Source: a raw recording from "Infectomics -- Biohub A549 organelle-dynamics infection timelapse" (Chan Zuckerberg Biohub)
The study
Live human lung adenocarcinoma cells (A549) carrying fluorescent reporters are filmed over time on Mantis, a combined label-free and light-sheet microscope, in three conditions: uninfected, dengue virus at MOI 5, and Zika virus at MOI 5. Each condition is one well with 81 fields; fields of one well can overlap, so they are not independent replicates.

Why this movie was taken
It is one field of the dengue well (B3), from a systematic collection on organelle dynamics during infection; it was not chosen for what it shows and may be uneventful. Left: fluorescence, green = CAAX-mScarlet (plasma membrane), magenta = H2B-IFP (nucleus). Right: label-free phase of the same field, one plane. No channel reports which cells are infected. 11 frames, 120 min apart, from 5 to 25 h after infection (taking the archive's 'hours post perturbation' as the first frame); 0.260 µm per pixel. Fluorescence is a projection that may not span the cells' whole depth, shown with gamma 0.7 and fixed contrast; the brightest parts can saturate. Bleaching, drift and focus are not corrected. Machine-predicted channels are not shown.

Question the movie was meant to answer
How do the shape, membrane, nuclei and number of cells in a dengue-exposed culture behave over this period, and does anything differ from uninfected or Zika-exposed wells?

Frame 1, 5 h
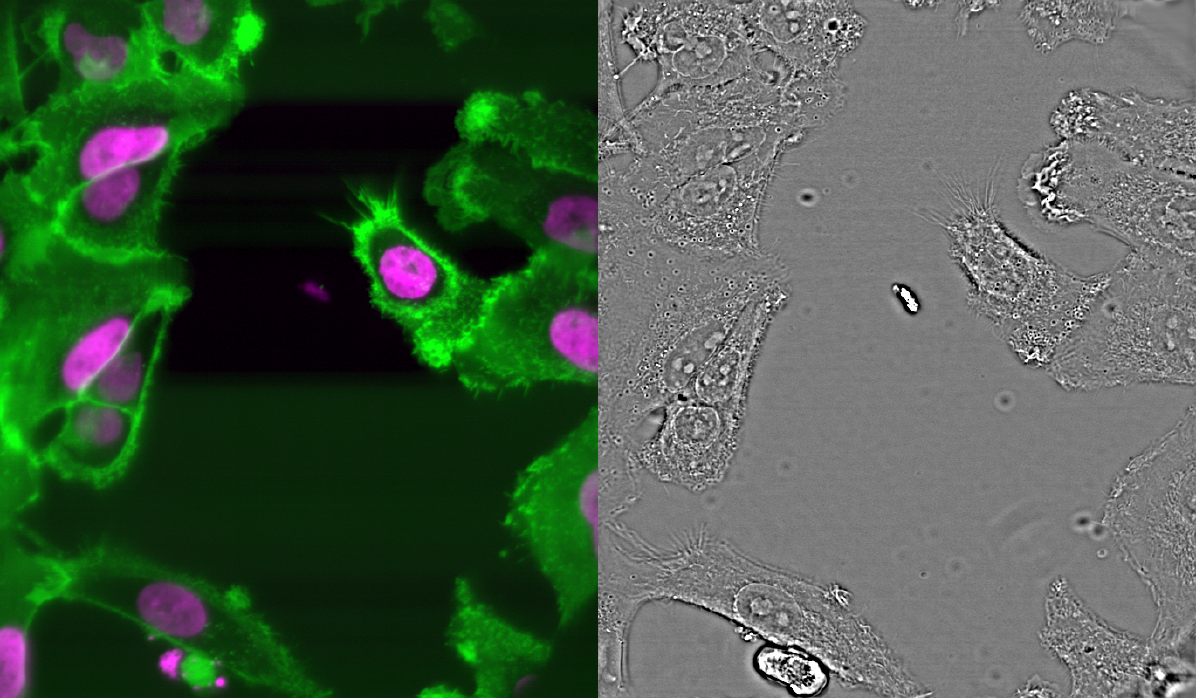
A549 cells are lung adenocarcinoma epithelial cells that adhere, spread, crawl and divide as loose sheets. CAAX-mScarlet is lipid-anchored to the inner face of the plasma membrane, so it reports edges, ruffles and protrusions; H2B-IFP sits in chromatin and reports nuclear shape, division and death. From other work, dengue enters by endocytosis, fuses in endosomes and replicates on remodelled ER, with new virions typically appearing from about half a day onward. The movie asks whether that hidden cycle eventually alters cell shape, membrane, nuclei or number. Neither reporter marks infection, so no cell here can be called infected.

At 5 h the culture looks largely healthy and subconfluent. Cells are flat and spread around a wide open space, and their oval nuclei show dark nucleolar gaps in H2B, with no condensed mitotic chromosomes. One cell at the border of the space extends a spray of thin processes, either filopodia or retraction fibres, while its neighbour carries a curved, ruffled lamella, suggesting active motility. Closely paired nuclei with membrane between them probably belong to abutting or overlapping cells, perhaps sisters. Beside the elongated lower cell, a compact refractile body with H2B-positive fragments is probably an apoptotic remnant; at this stage, it need not reflect virus.

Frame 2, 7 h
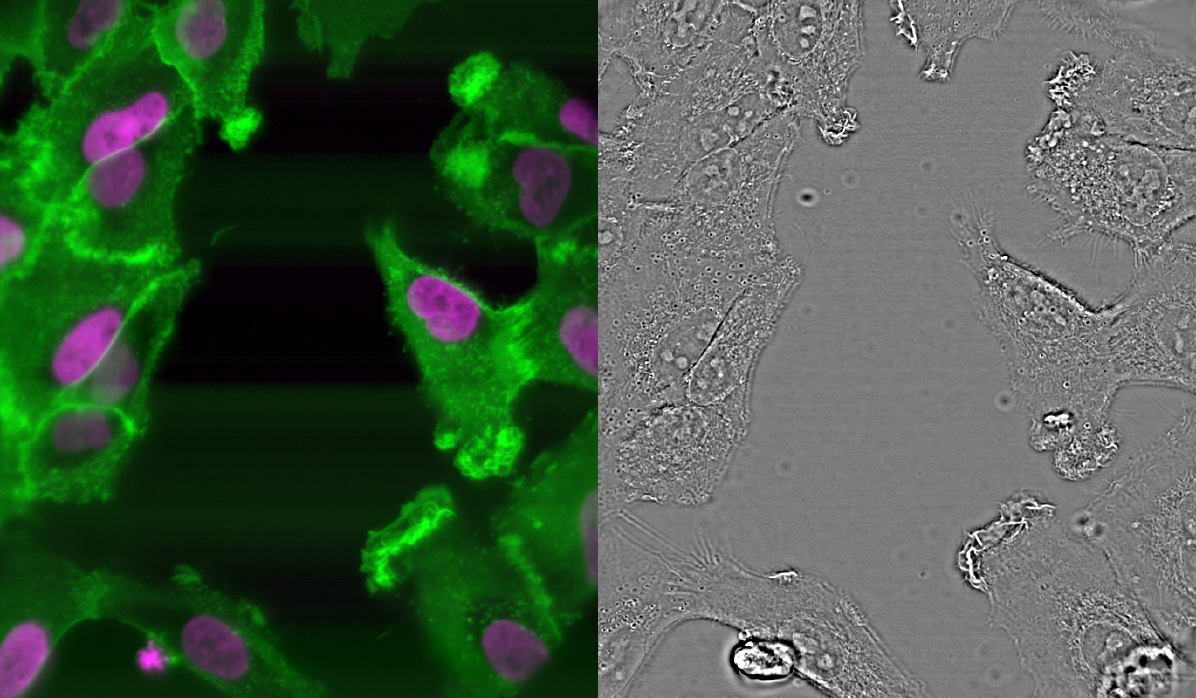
The cells bordering the gap are crawling and spreading into it. The cell that bore the spray of processes has lengthened in the opposite direction: its former spiky end is now a narrow tail, while its other end has broadened and carries ruffled lobes rich in CAAX-mScarlet. That makes the earlier spray more likely retraction fibres than filopodia. The nucleus followed toward the ruffled end and now looks indented or folded, with dimmer H2B, probably because the cell flattened and its cytoskeleton pulled on the nucleus; no condensed chromosomes point to division.

Below it, another cell has pushed forward a broad lamella edged with folded membrane, and its nucleus has come into view. In other migrating cells, Rac and Arp2/3-driven actin builds such ruffles, and stacked membrane would brighten the reporter here. The sheet across the gap barely moved. The probable apoptotic remnant persists, with its H2B now one compact clump. This is ordinary motility, with no distinguishable viral effect.

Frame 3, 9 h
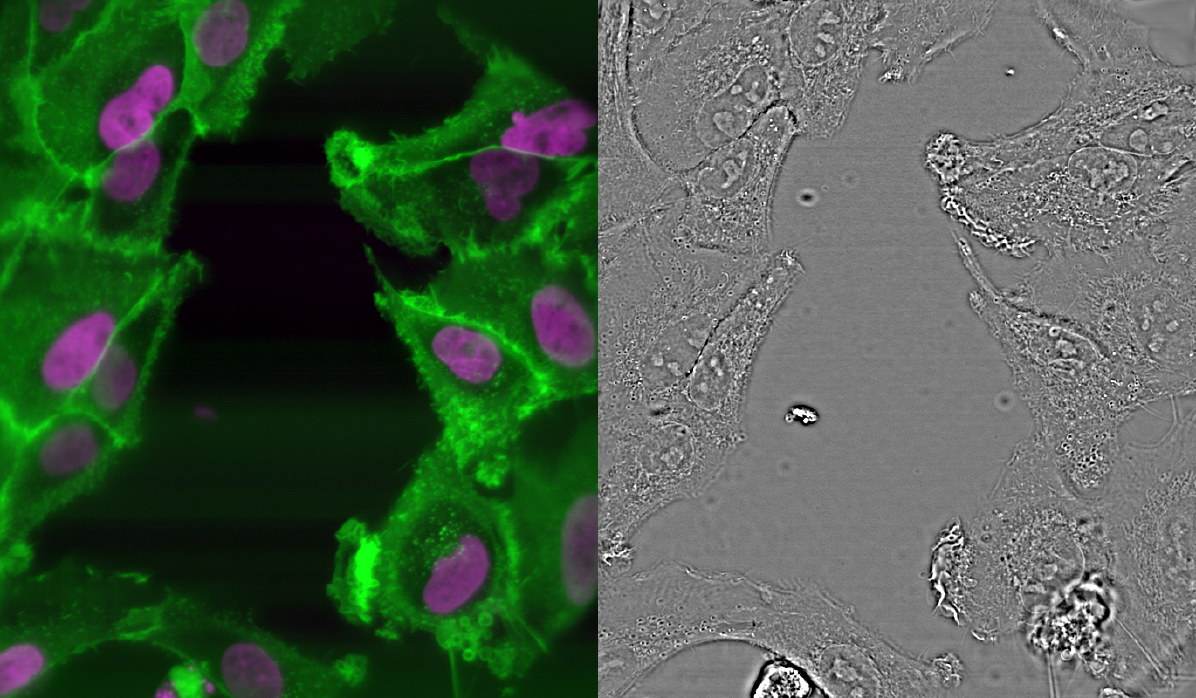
The gap is narrowing mainly from one side, as cells there advance while the facing sheet's free edge hardly moves. The upper pair pushes a shared, ruffle-tipped front into the space, keeping a continuous CAAX-rich line between them that suggests maintained contact. The lower cell has carried its nucleus forward behind its ruffle, leaving straight retraction fibres. At its rear sits a dense, refractile cluster of CAAX-ringed vesicles with at most a faint H2B haze. A refractile body already lay beside this nucleus at 7 h, so the cluster was probably dragged along rather than newly shed, and may be remains of a dead cell.

The elongated cell has lost most of its ruffling where it now meets that neighbour, consistent with contact inhibition of locomotion. Its nucleus is smoother again, supporting reversible mechanical deformation. The upper pair's nuclei are instead lobed, one with a small chromatin bud; squeezing during migration or the nuclear irregularity common in cancer lines could explain this.

No mitosis is visible. The probable apoptotic remnant persists, and a faintly H2B-positive fragment lies in the gap. None of this specifically indicates dengue.

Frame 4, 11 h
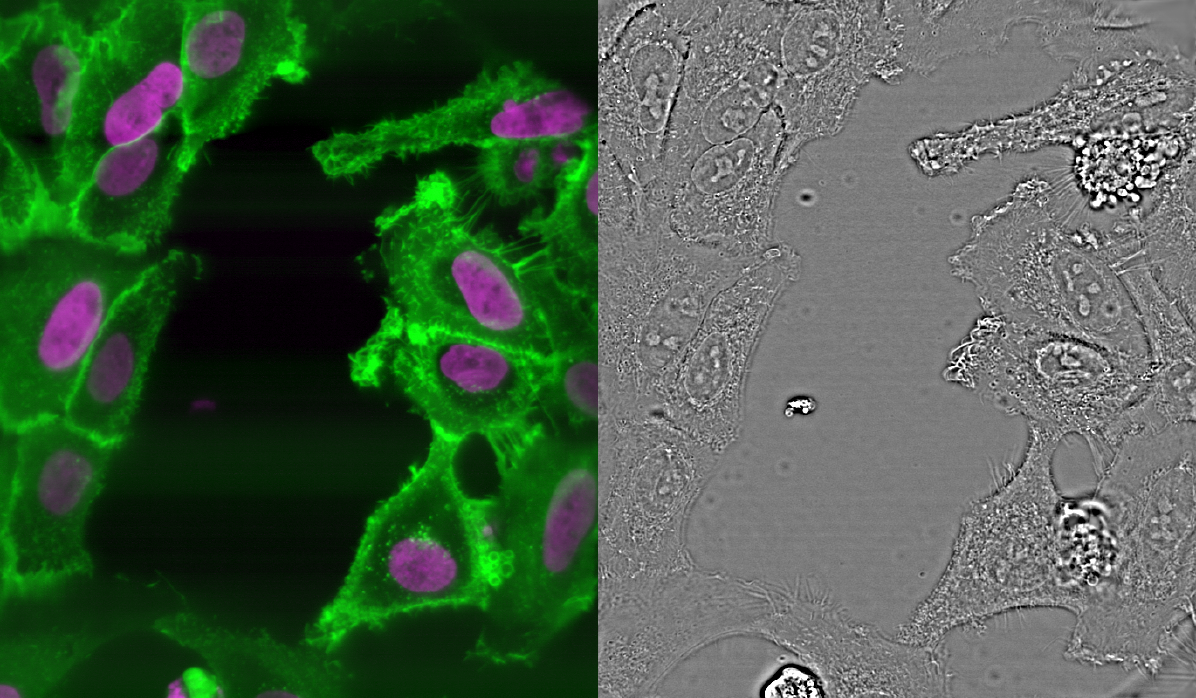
One cell of the upper pair has probably died by apoptosis. Its broad ruffled front is gone, and its body has collapsed into a cluster of blebs, with H2B reduced to small, separate clumps. That argues against mitotic rounding, which would show a chromosome plate. In apoptosis, caspase-driven actomyosin contraction produces such blebbing while chromatin condenses and fragments. The lobed nucleus at 9 h may therefore have been an early sign of trouble, though its partner keeps a nuclear bud and remains spread, drawn into a narrow, spiky arm.

The neighbour behind has moved into the vacated space, its smooth nucleus carried forward, ruffles ahead and retraction fibres stretched toward the dying cell. The cell below now ruffles again. The lowest cell has lost its ruffle, contracted into a triangle and reached the lower sheet, leaving an opening behind it. The vesicle cluster beside it now contains a compact speck of H2B, so it is probably the remains of an earlier dead cell carried by or stuck to living neighbours.

Dengue could have contributed, but a single death among unmarked cells cannot show it.

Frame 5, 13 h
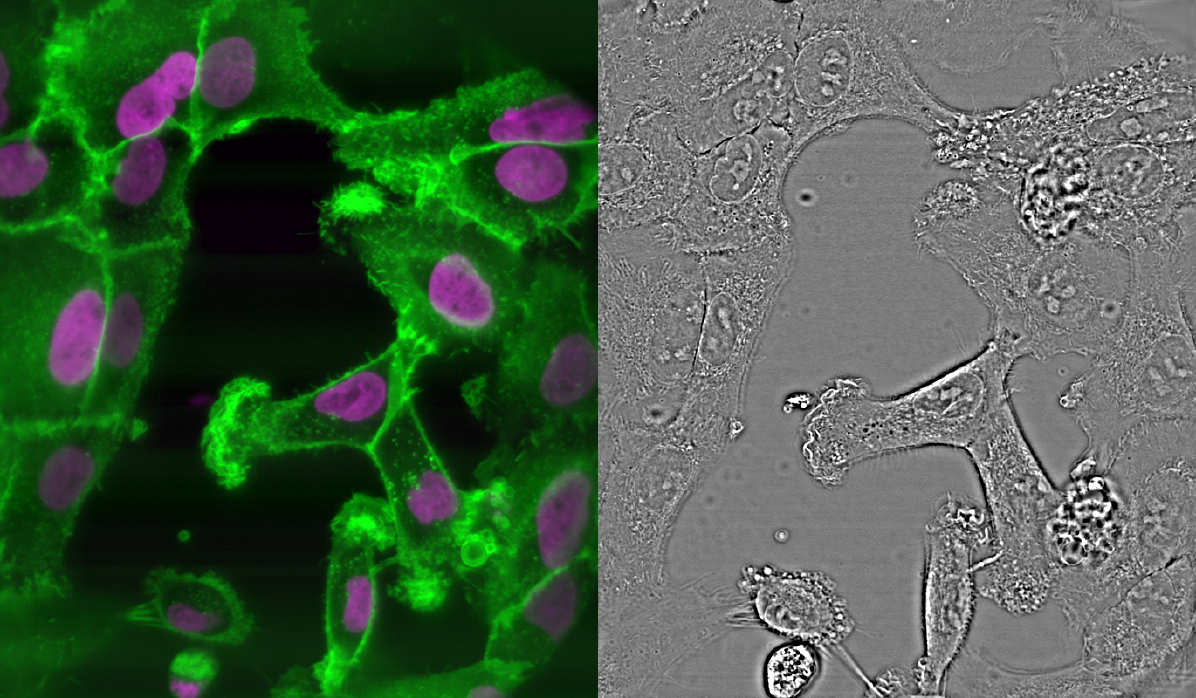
The cells have begun to bridge the gap near its top, where the surviving partner's spiky arm meets an extension from the facing sheet. That sheet, mostly static until now, leaves a smooth, concave edge that suggests tension. A neighbour with a smooth nucleus occupies the dying cell's place and abuts the survivor along a CAAX-rich line; the blebbed remnant persists nearby without clear H2B. The survivor's still-lobed nucleus weakens my suggestion that lobing signalled trouble.

The middle cell has released much of its rear contact and elongated into the gap behind a fan-shaped ruffle, its nucleus following. The formerly triangular cell has lengthened to stay in contact, its nucleus now indented, probably by stretching.

Near the bottom, the thin sheet has withdrawn and two small cells with small nuclei appear. One is narrow with a ruffled tip; the other is oval, fringed with blebs and held by straight tethers. Their H2B levels differ about twofold, so they are probably not sisters from one division. The oval cell's dim H2B would suit contraction of the thin cell that lay there, and the narrow one may have crawled in. Nothing here identifies a dengue effect.

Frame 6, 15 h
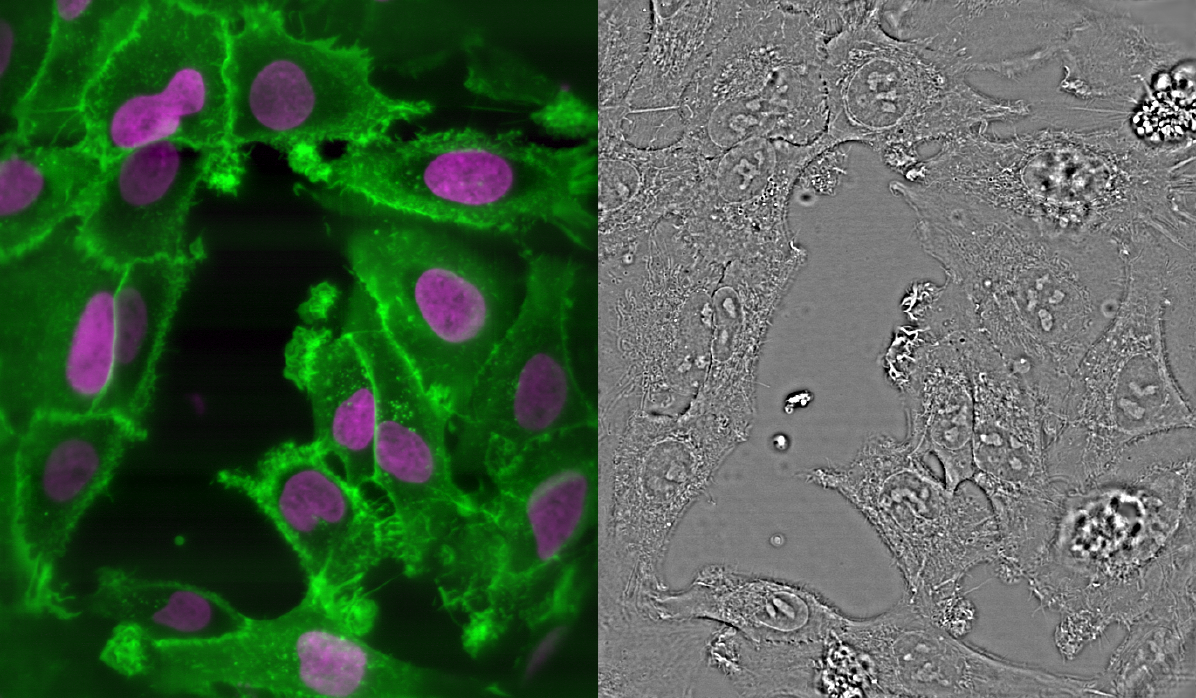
The motile cells have shifted from thrusting into the gap to packing alongside each other. The middle cell has pulled back its long arm, so the gap reopens there. Its ruffles have shrunk to smaller folds, and it now lies parallel to its neighbour along a continuous CAAX-rich line, suggesting that cell contact has redirected its protrusion. The narrow cell below has probably moved up and spread, with a notched nucleus and a ruffle facing the gap. Flattened cells also span more of the gap's lower end.

At the top, the facing sheet has advanced with a spiky edge, and the bridge persists with small holes. The lobed-nucleus survivor is no longer recognisable. A refractile cluster with a tiny H2B speck near its former place could be its remains, though it may simply have left the field. Two older remnants appear to overlie intact, smooth nuclei; neighbours may be crawling beneath or engulfing them. No mitosis is visible, and dengue's contribution remains undetermined.

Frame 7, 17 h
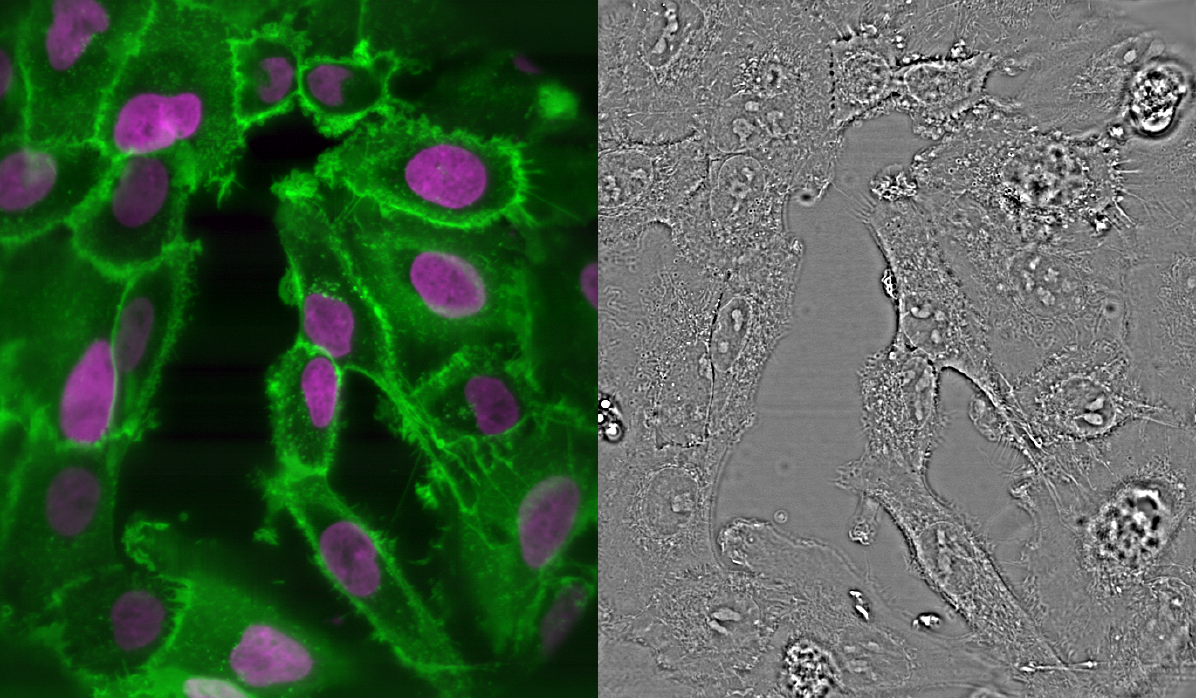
One cell at the top of the gap has probably divided. Where a single spread cell held one large, round nucleus at 15 h, two small cells now lie side by side, each with a small, notched nucleus and bright CAAX-mScarlet along their shared border. Mitosis itself fell between frames, but this pairing suggests daughters reforming their nuclei and respreading. Dengue exposure therefore has not stopped division throughout this culture.

The motile group has rearranged from side by side to end to end. The notched-nucleus cell has turned from the gap and elongated away, while one of the pair trails a long tail with retraction fibres, so a new opening appears behind them. Below, the sheet has pushed a thin lamella with a curled, ruffled tip into the gap.

The coarse, refractile material over the large upper nucleus moves with that cell. At 13 h the blebbed remnant lay about 20 µm from the nearest smooth nucleus, so the living cell has probably engulfed the remains of the cell that died at 11 h, or carries them stuck to its surface; a thick, granular cytoplasm is less likely.

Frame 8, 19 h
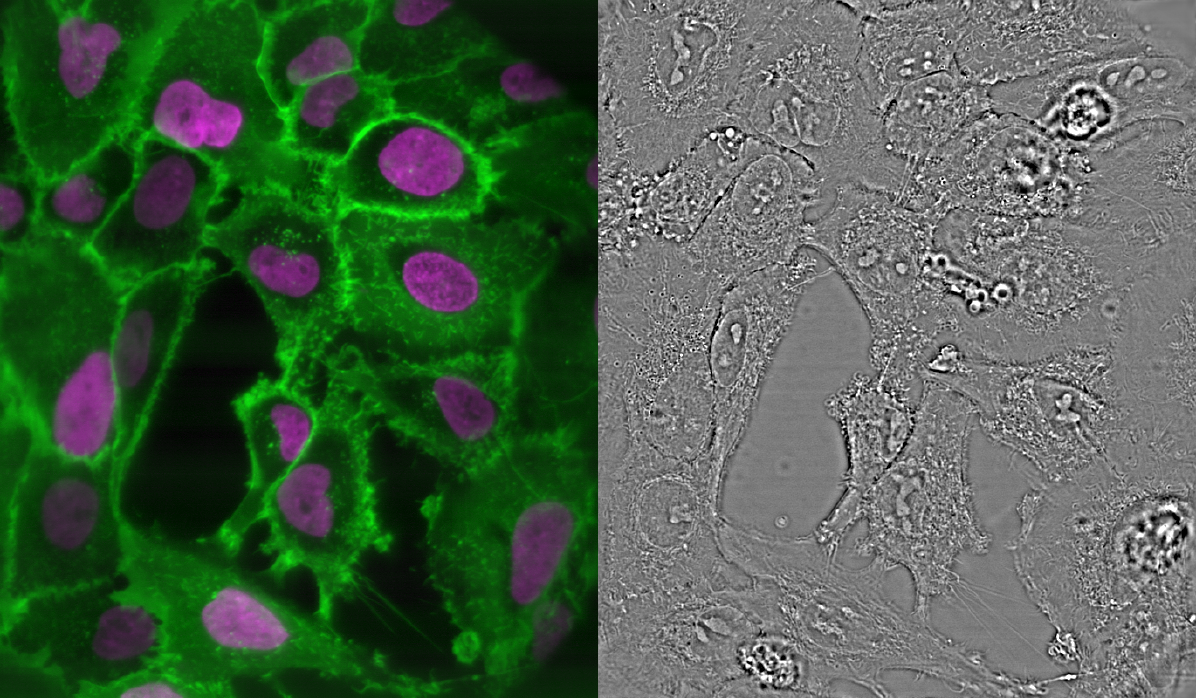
The cells have closed the upper part of the gap, mainly because one motile cell reversed its stretched shape. It has withdrawn the long tail it trailed at 17 h, moved its body and nucleus upward, and spread until its edge meets the facing sheet, leaving only small holes. Its CAAX-positive puncta now sit in the hollow of a bean-shaped nucleus. They are probably endosomes or Golgi-derived vesicles, which often gather by the centrosome.

Beside it, a cell with one large nucleus may be preparing to divide. Its H2B, smooth in every earlier frame, has become coarsely speckled across an unbroken oval nucleus, as expected when chromatin begins to condense in prophase.

Below, the next two cells have gone from end to end to side by side. The lower one has shortened and broadened, leaving straight retraction fibres across the opening behind it. The group is therefore filling one space while uncovering another.

The presumed daughters at the top have flattened and now show clear nucleoli, which strengthens the case for a recent division. No new death is evident, and the motility gives no clear sign of a dengue effect.

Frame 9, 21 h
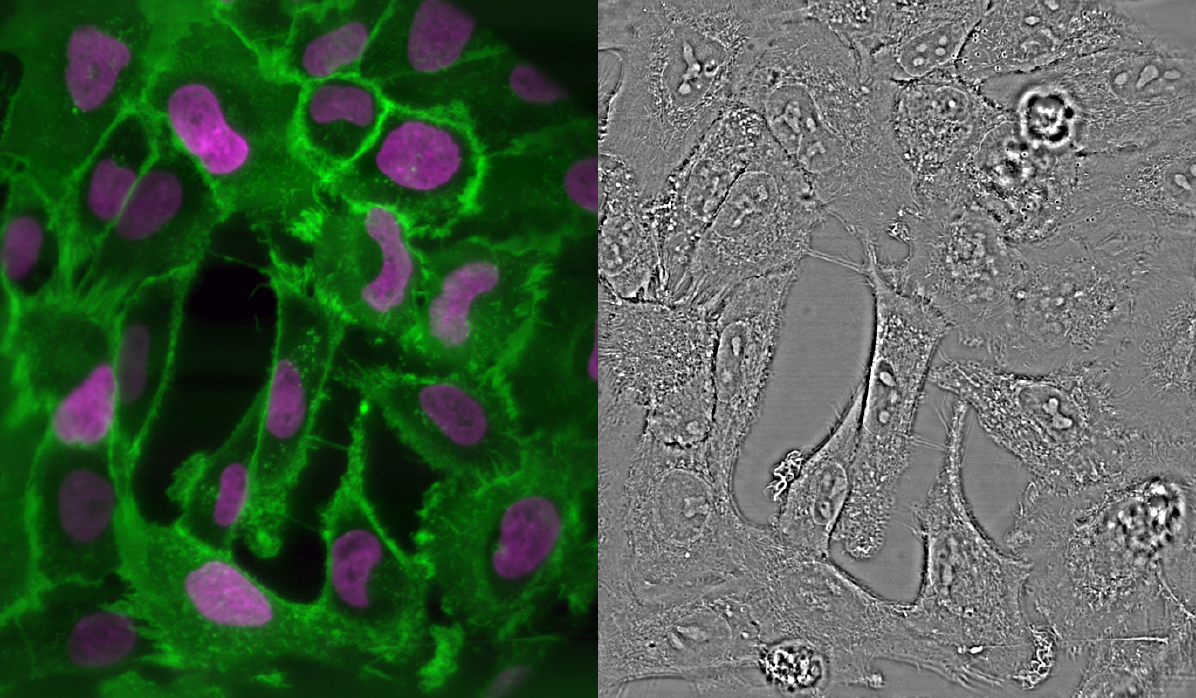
The cell that had closed the upper gap has turned back. Its CAAX-positive puncta identify it, now elongated with its nucleus carried about 34 µm downward and a ruffled tip leading. The gap has not returned to its earlier extent: the bright-nucleus cell above has spread down, its border closing the top, and only a narrow strip crossed by thin strands has opened where the motile cell left. Open area in the field is in fact the smallest so far. The two cells that lay side by side have separated. The smaller has moved toward the lower sheet with a ruffle facing the gap. The notched-nucleus cell has probably advanced along its earlier straight fibres, so some of these may have been forward contacts, and it now drags a long tail. Such reversals suggest that actin-driven polarity is being reset repeatedly.

The cell whose chromatin was speckled at 19 h has very probably divided. Two strongly curved nuclei with indistinct nucleoli occupy its place; they match in H2B level, as sisters should, though each is already nearly as large as the parent nucleus. Mitosis itself fell between frames. Continued motility and division show no gross loss of function, but cannot reveal which cells dengue has infected.

